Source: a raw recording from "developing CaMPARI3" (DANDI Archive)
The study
CaMPARI is a fluorescent calcium sensor that violet light converts permanently from green to red while calcium is high; it also dims reversibly when it binds calcium. To develop CaMPARI3, the authors expressed CaMPARI1 and candidate variants in mice with viral vectors and compared them by two-photon imaging of living visual cortex.

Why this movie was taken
It is one of many recordings made to compare variants, and may be uneventful. Mouse phpV17-3 (P60) carries CaMPARI1 variant 17, delivered by retro-orbital PHP.N virus. Imaging was at 950 nm, 140 µm deep by the recording's name, during visual stimulation of unrecorded type and timing. Left: fluorescence; active neurons should get darker. Right: same area, fall below each pixel's 85th percentile in this clip, in noise units (1 black, 15 white), so a calcium rise should look white. The clip runs 0–59.6 s in 150 frames, each averaging 12 raw frames (about 0.4 s), with smoothing in time and space. It is a 172 × 172 px crop of a 512 × 512 field, enlarged 2-fold, placed using the authors' traces, so not a random sample. No scale; no motion or bleaching correction. Noise mottle, tissue movement, bleaching, stray light or vessel shadows can also show.

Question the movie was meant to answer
Does the sensor's fluorescence change in cells of visual cortex during the recording, and if so where and when?

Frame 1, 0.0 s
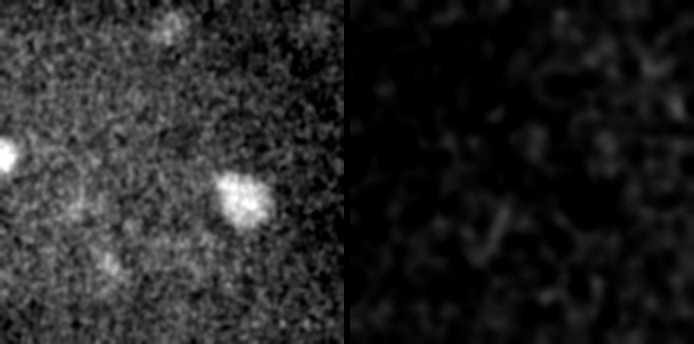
This is superficial visual cortex, probably upper layer 2/3 at 140 µm, where neurons receiving visual and local input fire sparsely. Each spike opens voltage-gated calcium channels, and pumps and exchangers then clear the calcium over hundreds of milliseconds or longer. The cells carry CaMPARI1 variant 17, whose calmodulin binds calcium and its partner peptide, changing the fluorophore's surroundings so that it dims until calcium falls again. Nothing here shows violet light being given, so the recording probes this reversible dimming rather than permanent photoconversion. A burst of spikes should appear as a soma darkening and then recovering.

One strongly expressing cell body dominates the field, a second is cut off at the edge, and a few faint patches may be weakly expressing or out-of-focus cells, as expected if viral delivery is uneven. The main soma is filled with no clear dark nucleus, so sensor may have entered the nucleus, or the optical section may blur it. The diffuse background is probably unresolved neuropil.

The main soma is bright and blank in the fall map, so it sits near its own upper fluorescence level, consistent with resting calcium. Early brightness before bleaching would look the same, and one frame cannot give absolute calcium. The faint mottle elsewhere matches no cell and is probably noise.

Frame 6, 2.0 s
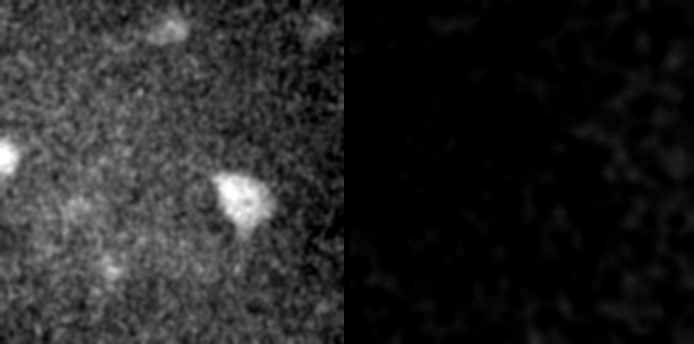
The labelled neurons show no detectable calcium rise over these two seconds. The main soma stays bright and blank in the fall map, and the cell at the edge does not darken either. Single spikes or small calcium rises could still go unseen, because dimming from one or two spikes may be lost in the noise.

What changes is the slice of the main neuron being sampled. Its rounded profile gradually becomes angular, with a short extension at its lower end and a small, slightly darker centre. The corners are probably the bases of dendrites, which would suit a pyramidal cell, and the centre may be nucleus, though it is too faint to be sure. A slight axial shift of the living brain would explain this better than calcium, which should dim the soma without reshaping it.

The neuropil brightens slightly and broadly as the fall-map mottle fades. That is the opposite of a calcium response, and is more likely tissue movement or stray light than synchronous calcium clearance.

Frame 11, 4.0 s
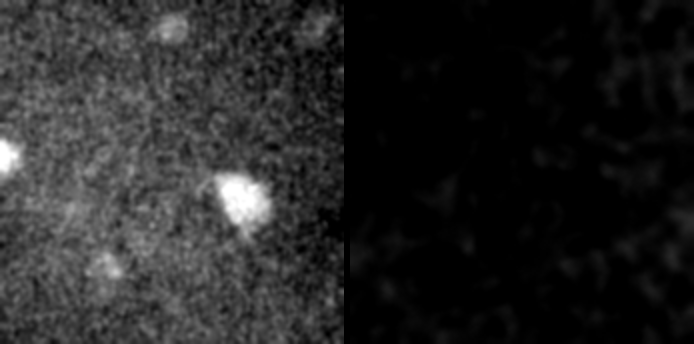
The labelled neurons still give no sign of a calcium rise. The main soma brightens by about a tenth instead of dimming, and stays blank in the fall map; the cell at the edge also brightens slightly. Falling calcium could brighten CaMPARI, but these cells brighten together and the soma changes too: its lower extension persists as a tapering process, a fine process appears at its upper corner, and its darker centre fills in. Continued slow axial drift of the tissue, bringing brighter parts of the cells into focus, explains this better. The filled centre says little about a nucleus, because the brightest part of the soma now reaches the limit of the display, and drift could also have carried a nucleus out of the slice.

The weakly expressing cells fit the same drift. The upper one becomes rounder, and the lower one spreads from a small spot into a broader, arch-like patch, possibly cytoplasm around a nucleus. A faint patch nearby fades into the neuropil without a matching fall-map signal, so it probably leaves focus rather than fires. The scattered fall-map mottle outlines no cell.

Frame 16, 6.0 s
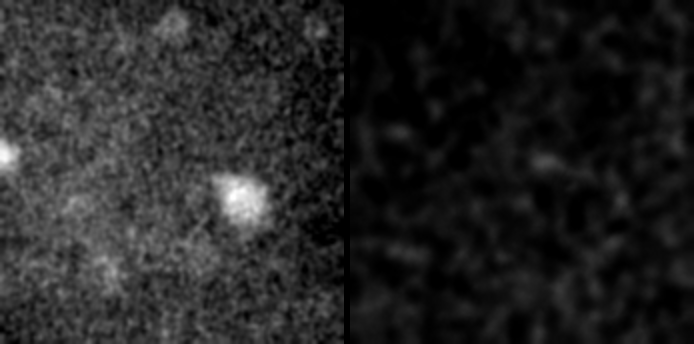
The main neuron now dims, but this is weak evidence for a calcium rise. From its brightest point at about 4 s the soma loses roughly a quarter of its brightness above the neuropil by 6.0 s, while also losing structure: a fine process at its upper corner and the tapering lower extension, probably neurites, fade, leaving a rounder, softer-edged profile. The neuron at the edge and both weakly expressing cells lose as much or more over the same seconds, the neuropil dims too, and the lower cell blurs into a diffuse patch.

Calcium binding would dim the sensor without rounding the soma, and would not be expected to take every labelled cell down together, so axial movement carrying the cells past their sharpest plane fits better, perhaps with a shared loss of light. A calcium contribution in the main neuron cannot be excluded.

The fall map stays nearly blank over most of the soma, with only faint patches at its margin and nearby. The soma has therefore mainly come down from unusual brightness rather than clearly below its usual upper level.

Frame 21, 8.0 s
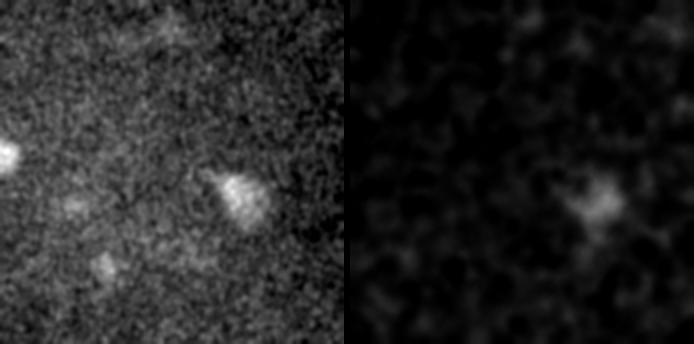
The main neuron now gives the first plausible sign of a calcium rise. Its soma keeps dimming in the descent that began at about 4 s, and by 8.0 s it has lost some 45% of its peak brightness above the neuropil; only from about 6.8 s is it low enough for the fall map to begin filling the cell body. A burst of spikes letting calcium accumulate would dim the sensor this way. The neuron at the edge regains brightness, the weakly expressing lower cell tightens into a compact spot and the neuropil recovers while this soma still falls, so a shared loss of light is unlikely. The upper weakly expressing cell does stay dim, so the main neuron may not be alone.

Movement still contributes. The fall appears first along one flank of the soma before spreading inward, and the cell becomes angular again, its upper corner bright and its fine process back. Refocusing would explain that shape, but simple defocus, which I favoured at 6 s, poorly explains a soma that dims while its edges sharpen. A dim nucleus entering the slice could. Faint branches in the fall map may be calcium in proximal dendrites or shifted processes. Recovery with unchanged shape would favour calcium.

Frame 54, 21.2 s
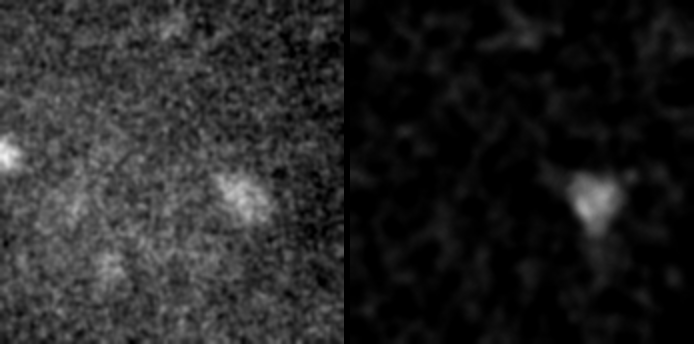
The main neuron now shows a convincing calcium response. After its dip at 8 s the soma brightens partway and levels off by about 12 s. It then dims until 16.0 s, when it is almost lost in the neuropil with about 60% of its remaining signal gone, and regains most of that by 19.2–20.0 s, while the fall map fills and then largely clears the cell body. A burst or train of spikes probably loaded the soma with calcium faster than pumps and exchangers could remove it. Slow release by the sensor may prolong the recovery: purified CaMPARI1 releases calcium at about 0.29 per second [PMC6202339], though variant 17 may differ.

The soma returns in place with a similar outline, and the neuron at the edge dips only briefly near 14 s, so movement or lost light explains this poorly. At 14.4 s the fall map also picks out the fine process, possibly calcium in a proximal dendrite.

The upper weakly expressing cell loses about half its brightness by 14.0 s, recovers by 18.4 s and then dims again. It may be responding too, though a small focus shift could do this to so faint a cell.

From about 20 s the main soma dims again, which suggests renewed firing. The dip at 8.0 s, followed by partial recovery and lying 8 s before this trough, now looks more like a first response.

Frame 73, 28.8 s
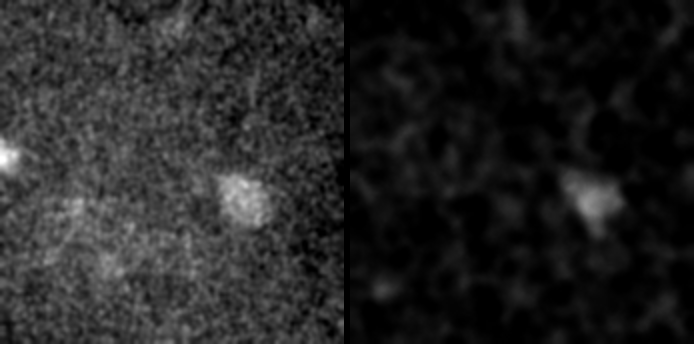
The main neuron goes through another deep calcium response and largely recovers, which supports the renewed firing I suggested at 21.2 s. Its soma keeps dimming to a trough at about 24 s, when the fall map fills the cell body most strongly, then regains its pre-fall brightness by about 28 s. Sustained or repeated spiking would explain the gradual descent, with calcium entry outpacing clearance until firing slackens. Recovery is half complete in about 2 s and probably combines calcium extrusion with slow unbinding from the sensor.

The neuron at the edge remains bright and the weakly expressing lower cell is still visible at the trough. The upper weakly expressing cell, however, stays dim from about 21 to 24 s and brightens again by 26 s, so it may share the response. The fall map also includes the main neuron's tapering lower extension, possibly calcium in a proximal dendrite.

The troughs at 8, 16 and 24 s are 8 s apart, and the falls began near 4, 12 and 20 s. Visual drive repeating every 8 s would do this: a related CaMPARI study alternated 4 s of drifting grating with 4 or 8 s of gray [PMC9871923]. The timing used here is unrecorded.

The renewed fall that begins at about 28 s comes with mottle and a dimmer lower cell, so movement or lost light may contribute.

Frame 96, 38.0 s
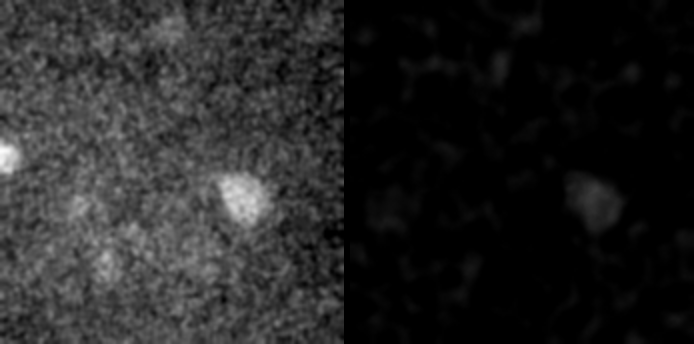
The main neuron goes through another deep calcium response and recovers more completely than before. The small fall at 28.8 s, which I partly blamed on movement, now looks mainly like its onset: the soma has dimmed steeply by 30.4 s, when the fall map fills the whole cell body, and its outline returns in place as it brightens. Renewed spiking probably loaded the soma again. It loses about 45% of its brightness above the neuropil, whereas the neuron at the edge dims only by about a sixth, so shared light loss cannot explain the depth. The upper weakly expressing cell dims too, at about 29 s, and recovers.

Recovery is well under way by 33.6 s, but the fall map is not almost blank until 36.4 s. The last signal shrinks toward the soma's interior, which recovers slightly behind the rim. Slower nuclear calcium clearance could do this, but nuclear and cytosolic calcium rose and fell alike in hippocampal neurons [PMC1950097], and no nucleus is resolved here, so a shifted slice or the thicker centre is equally possible.

This fall begins at about 28 s, 8 s after the previous onset, so it keeps the rhythm even though its trough, near 31 s, comes about a second early; firing may have ended sooner. At 38.0 s a faint, even fall fills the soma again, on time for the next cycle but much weaker.

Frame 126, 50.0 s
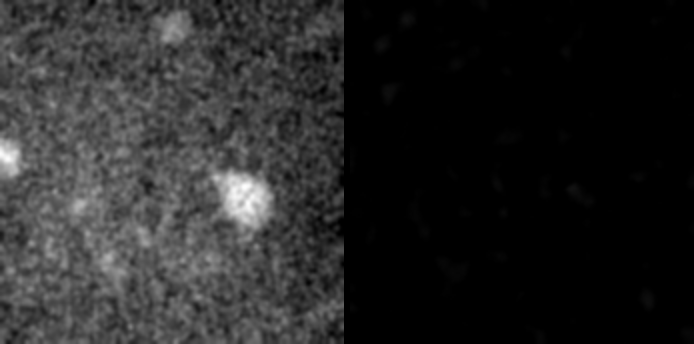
The main neuron's calcium responses become small, but they do not stop. The faint fall seen at 38.0 s takes only about a tenth of the soma's brightness and clears by 42 s. The soma then brightens to a peak near 44 s, dims by about 16–18% to a trough near 48.4 s, and is recovering at 50.0 s. The fall map shows little of this second dip, with only patchy signal on the cell's flank, because the soma is now brighter than the level the map measures from. Weaker spiking would explain both dips. The outline also shifts a little, so movement may contribute.

The soma climbs back to more than four fifths of its early peak, which shows that the earlier dips were largely reversible, as calcium unbinding predicts; heavy bleaching or permanent photoconversion would have left it dim.

The second dip begins near 44 s and bottoms near 48 s, keeping the 8 s cycle of the deep responses at much lower depth. Repeated visual drive that this cell now prefers less would do that, as would adaptation. The upper weakly expressing cell again dims in the same cycles, losing more than a third of its brightness by 47 s and recovering by 50 s. The edge neuron again shows no clear response.

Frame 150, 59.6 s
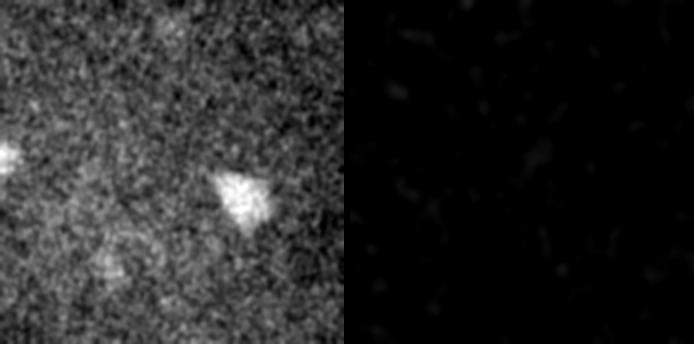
The main neuron makes only one more shallow dip before the recording ends, with somatic calcium otherwise apparently near rest. The soma brightens to about 52 s, loses about a tenth of its brightness by 55.6 s, and is bright again at 59.6 s; the fall map stays nearly blank because this is still close to its upper level. The dip falls where the 8 s cycle predicts, but alone it is too small to separate from baseline variation. The cell therefore fired strongly in the earlier cycles and weakly, if at all, in the last three, as a change in stimulus, adaptation or network state could produce; without stimulus timing these cannot be separated. Isolated spikes could still be hidden.

The soma alternates between rounded and angular, ending nearly triangular with its lower taper distinct, without dimming deeply. Small tissue movements therefore seem to reshape this cell without mimicking its deep falls, which strengthens the calcium reading of those events.

The edge neuron stays bright. The upper weakly expressing cell has already dimmed by about 54 s and stays faint to the end with almost no fall-map signal, so here drift or noise is as likely as firing. Its earlier repeated dips make it a possible second responder; the main neuron remains the only convincing one.

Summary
CaMPARI1 variant 17 reports spiking indirectly: spikes admit calcium, the sensor's calmodulin binds it, and the fluorophore dims until calcium is cleared. One strongly expressing neuron, possibly pyramidal, did nearly all the convincing signalling. It was brightest at about 4 s, then lost some 45% of its brightness above the neuropil by 8 s; the other labelled cells dimmed too at first, so movement contributed, but this soma kept falling as most of the others recovered. Three further deep, reversible falls of about 45–60% began near 12, 20 and 28 s and reached troughs near 16, 24 and 31 s. Each probably reflects a burst or train of spikes loading calcium faster than pumps and exchangers removed it, with slow unbinding perhaps prolonging recovery. Shallow dips of about 10–18% followed at about 38–41, 48 and 56 s, and the soma ended bright, consistent with calcium near rest. The upper weakly expressing cell dimmed repeatedly in the same cycle and may also respond. The neuron at the edge and the lower weakly expressing cell gave no clear response.

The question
Yes: fluorescence clearly changes in the main neuron, and possibly in the upper weakly expressing cell. The movie answers clearly where and when the large falls occur, but only partly what caused them. The 14.4–16.0, 23.6–24.8 and 30.4 s frames show the deep falls; 21.2 s shows one beginning; 36.4 and 59.6 s show recovery. Return in place, a bright neighbour at the edge and later shape changes without deep dimming argue for calcium over movement, bleaching or lost light. The fall at 4–8 s mixes movement with a probable response; the shallow dips near 38–41, 48 and 56 s remain uncertain singly, but they continue the same cycle. The 8 s timing favours visual drive over spontaneous firing, but without stimulus records this is not proved, and small responses in other cells could be missed.

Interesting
1. The main neuron follows an 8 s cycle, with falls beginning near 4, 12, 20, 28, 36–37, 44 and 52 s, deepest in the second and third cycles and then weakening. The upper cell and, faintly, the neuropil share the period, and three other variant 17 recordings, from this mouse and another, show field-wide dimming every 8 s at nearly the same phase from recording start; a variant 12 recording did not. A related CaMPARI study showed gratings in eight directions, 4 s each with 4 or 8 s of gray between, five times over [PMC9871923]; eight directions with 4 s gaps, repeated five times, take 320 s, about the length of this whole recording. A direction-tuned cell in such a series would respond this way. Moderate confidence in visual drive, low in tuning, since stimulus-locked movement or adaptation could contribute. Test: align all repeats to recorded stimuli, including shuffled orders and a blank screen.

2. The fine process (14.4 s) and lower taper (23.6–24.8 s) joined the fall, perhaps calcium entering proximal dendrites with back-propagating spikes. Low to moderate confidence, since soma blur or movement could do it. Test: faster, motion-corrected imaging with a calcium-insensitive second label.

3. The soma's interior held the last fall-map signal after the 31 s trough, recovering slightly behind the rim. Slower nuclear clearance is possible if sensor enters the nucleus, but the interior did not consistently fall by a larger fraction than the rim, and nuclear and cytosolic calcium changed alike in hippocampal neurons [PMC1950097]. Low confidence, because thickness and focus differ across the cell. Test: a nuclear marker, nucleus-targeted and nucleus-excluded sensor, and z-stacks.

